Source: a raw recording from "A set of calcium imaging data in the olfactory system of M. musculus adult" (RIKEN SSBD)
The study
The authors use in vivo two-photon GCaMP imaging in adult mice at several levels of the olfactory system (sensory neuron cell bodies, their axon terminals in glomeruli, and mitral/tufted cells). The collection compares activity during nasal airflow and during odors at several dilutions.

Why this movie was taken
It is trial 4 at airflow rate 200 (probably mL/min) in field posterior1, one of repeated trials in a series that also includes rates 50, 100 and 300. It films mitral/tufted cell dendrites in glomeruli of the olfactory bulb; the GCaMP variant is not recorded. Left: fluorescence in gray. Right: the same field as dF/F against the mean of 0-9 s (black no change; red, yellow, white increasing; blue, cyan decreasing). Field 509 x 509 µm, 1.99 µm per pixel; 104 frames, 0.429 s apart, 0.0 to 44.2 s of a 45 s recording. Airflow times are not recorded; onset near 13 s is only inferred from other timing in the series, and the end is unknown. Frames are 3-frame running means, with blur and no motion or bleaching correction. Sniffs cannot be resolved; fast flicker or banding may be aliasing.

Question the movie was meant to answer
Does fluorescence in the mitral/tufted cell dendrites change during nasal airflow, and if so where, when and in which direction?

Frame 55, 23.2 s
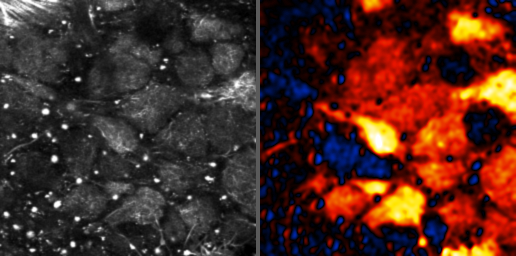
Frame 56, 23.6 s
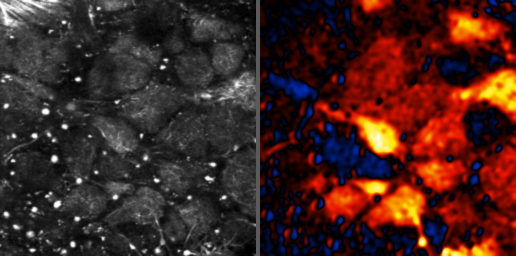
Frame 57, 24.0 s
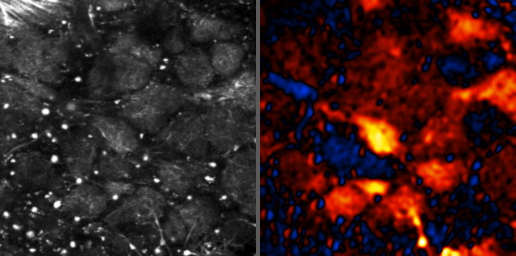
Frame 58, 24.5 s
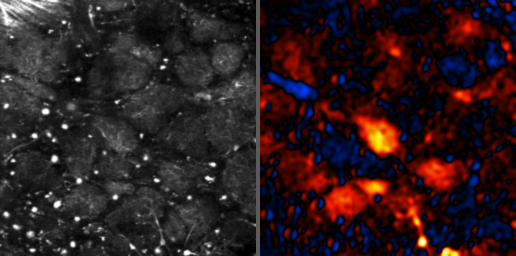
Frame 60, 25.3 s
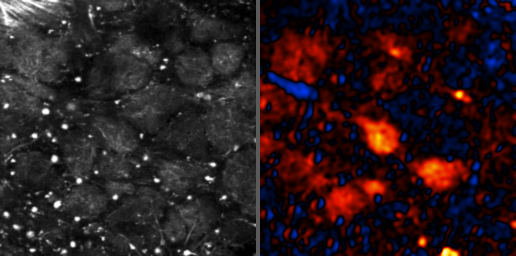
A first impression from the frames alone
A single neurite and its possible cell body brighten as their tuft switches off. The frames show the process and its rounded end brightening at 23.6-24.0 s while the strong lower tuft loses most of its calcium. They remain the clearest signal there at 24.5-24.9 s and are nearly gone by 25.3-26.2 s. Shared loss of input followed by GCaMP decay would dim both together. The notes report the same event in the other trials at this rate. I infer an OFF-type or disinhibited cell, perhaps an external tufted or periglomerular-like cell, or one mitral/tufted cell released from inhibition. OFF responses are known in neurons around glomeruli from other work with odor; whether airflow alone evokes them is not settled by this movie.

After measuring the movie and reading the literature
One neuron brightens again as airflow responses end
In a mouse's olfactory bulb, one small neuron brightens when nasal airflow seems to start and again about 11 seconds later, just as the glomerulus it connects to goes dark; it did this in five of six recordings, missing only in the one at the lowest flow.

What is missing comes first. Airflow and breathing were not recorded and flow duration does not vary, so these movies cannot show that the event is tied to the end of flow and not to a fixed delay after its start. Jitter between five trials did not settle it. Cell type and inhibition are likewise untested.

What is seen is one neuron in one field, in 5 of 6 movies. Its pear-shaped body, about 11 um wide, sits below a strongly responding glomerulus and sends a process into it. At the inferred start of flow it brightens, about three frames after the tuft. Near 24 s most active glomeruli step down together. In the same frames the cell brightens again, from 188 to 322 units against a baseline of 11 +/- 5, while its tuft falls from 294 to 146. The proximal process goes from 248 to 433.

The rise is real in the pixels. Raw values climb 39-53% in five movies while 59 control spots stay near 1.0; filtering the tuft signal cannot create it; the local static pattern holds at r about 0.99, which argues against refocusing. The running mean can blur a rise but not make one. At rate 100 the process was almost at base (98 against 87) before rising to 210. At rate 50 there is no second rise, but neither is there a field step, and the plane may differ.

Several measurements narrow the first reader's account. The cell is ON-OFF, not OFF. Its branches inside the tuft do not rise; they merely fade more slowly. It is not alone: 18 of 992 blocks rise at that time in 5 of 5 positive movies, only two of them on this cell. And soma and tuft do not reliably oppose each other on the plateau.

Release or rebound from inhibition when the glomerulus falls silent is my best single explanation, at about 50%. A shared drive, such as a valve transient or a resumed breath, is next; sniff bursts alone are known to raise mitral/tufted fluorescence in clean air.

The nearest paper I opened, PMC3578271, already shows OFF cells beside glomeruli with odor, and proves them by varying duration. What is left is one ON-OFF cell with airflow as the stimulus. The likely source paper could not be read. A robust single-cell example of a known kind.

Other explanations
1. Common offset drive, such as a valve pressure transient or a resumed breath exciting the cell directly: about 25%. For: regions elsewhere rise at the same time in 5 of 5, and sniff bursts raise M/T signal even in clean air. Against: its own tuft shows no second rise, though an average over many dendrites could hide a few.
2. Late excitation at fixed delay, or another process intrinsic to the cell (for example recovery from depolarization block): about 18%. For: onset jitter correlates 0.79, n = 5. Against: absent at rate 50, where an ON response is present, but that plane may differ.
3. Unmasking by falling tuft signal or slower GCaMP decay: under 3% for the soma and proximal process, because raw values rise and filtering of the tuft cannot give it. It is sufficient for the branches inside the tuft.
4. Focus or brain movement: about 4%. 59 spots and the adjacent spot are unchanged; local pattern r about 0.99 over the event. A small axial move affecting this cell alone is not strictly excluded.
5. Periglomerular rather than tufted cell: about 15%, overlapping with the mechanisms above.

Processing: a 3-frame running mean can shift and broaden a rise by about a frame but cannot make one. Choice of frames is not at issue, since all 104 were measured. The result does not use the dF/F panel. The movie is a single optical section; 8-bit display and smoothing limit absolute values.

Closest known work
Nearest: PMC3578271 (opened). Juxtaglomerular neurons with OFF calcium responses to odor (3% of responding cells), proved by varying odor duration; 4 of 7 inhibited cells showed rebound. Same: rise at stimulus end beside a glomerulus. Differs: odor, and the example cell shown is OFF. Left as new here: airflow as the stimulus, and an ON-OFF pattern in one cell whose process enters a glomerulus that is switching off; n = 1 cell, and without the duration test.
PMC6397952 (opened): some M/T cells signal odor concentration decrements; total airflow was held constant, spikes only.
PMC3610170 (opened): clean-air sniff bursts raise M/T signal and odor offset can give apparent responses through sniffing; supports a rival.
PMC3027679 (opened): rat M/T cells under controlled nasal flow; no offset passage found.
PMC13116878 (opened): airflow-driven glomerular activity; no offset cell in the passages read.
PMC5890244, PMC4219419, PMC8059884 (opened): keyword passages only; no cell rising at offset found.

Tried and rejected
- OFF-only label: rejected, the cell has an equal ON peak.
- Rise in branches inside the tuft: not found.
- Uniqueness of the cell: my stricter map (rise and return) gave two strong sites, both on this cell, but the block map without a required return found consistent rises elsewhere in 5 of 5. Sites (162,51) and (232,47) also pass; (51,133) fluctuates too much at rest to count. Uniqueness dropped.
- Plateau anticorrelation as evidence of inhibition: rejected, inconsistent across movies and lags.
- Onset versus offset locking by trial jitter: inconclusive, five trials, correlations 0.31 (field fall), -0.29 (tuft fall) and 0.79 (onset) with the cell's fall; 0.64 between field fall and cell peak.
- Literature: ten searches used, no open report of an airflow-offset response in a mouse M/T cell found.

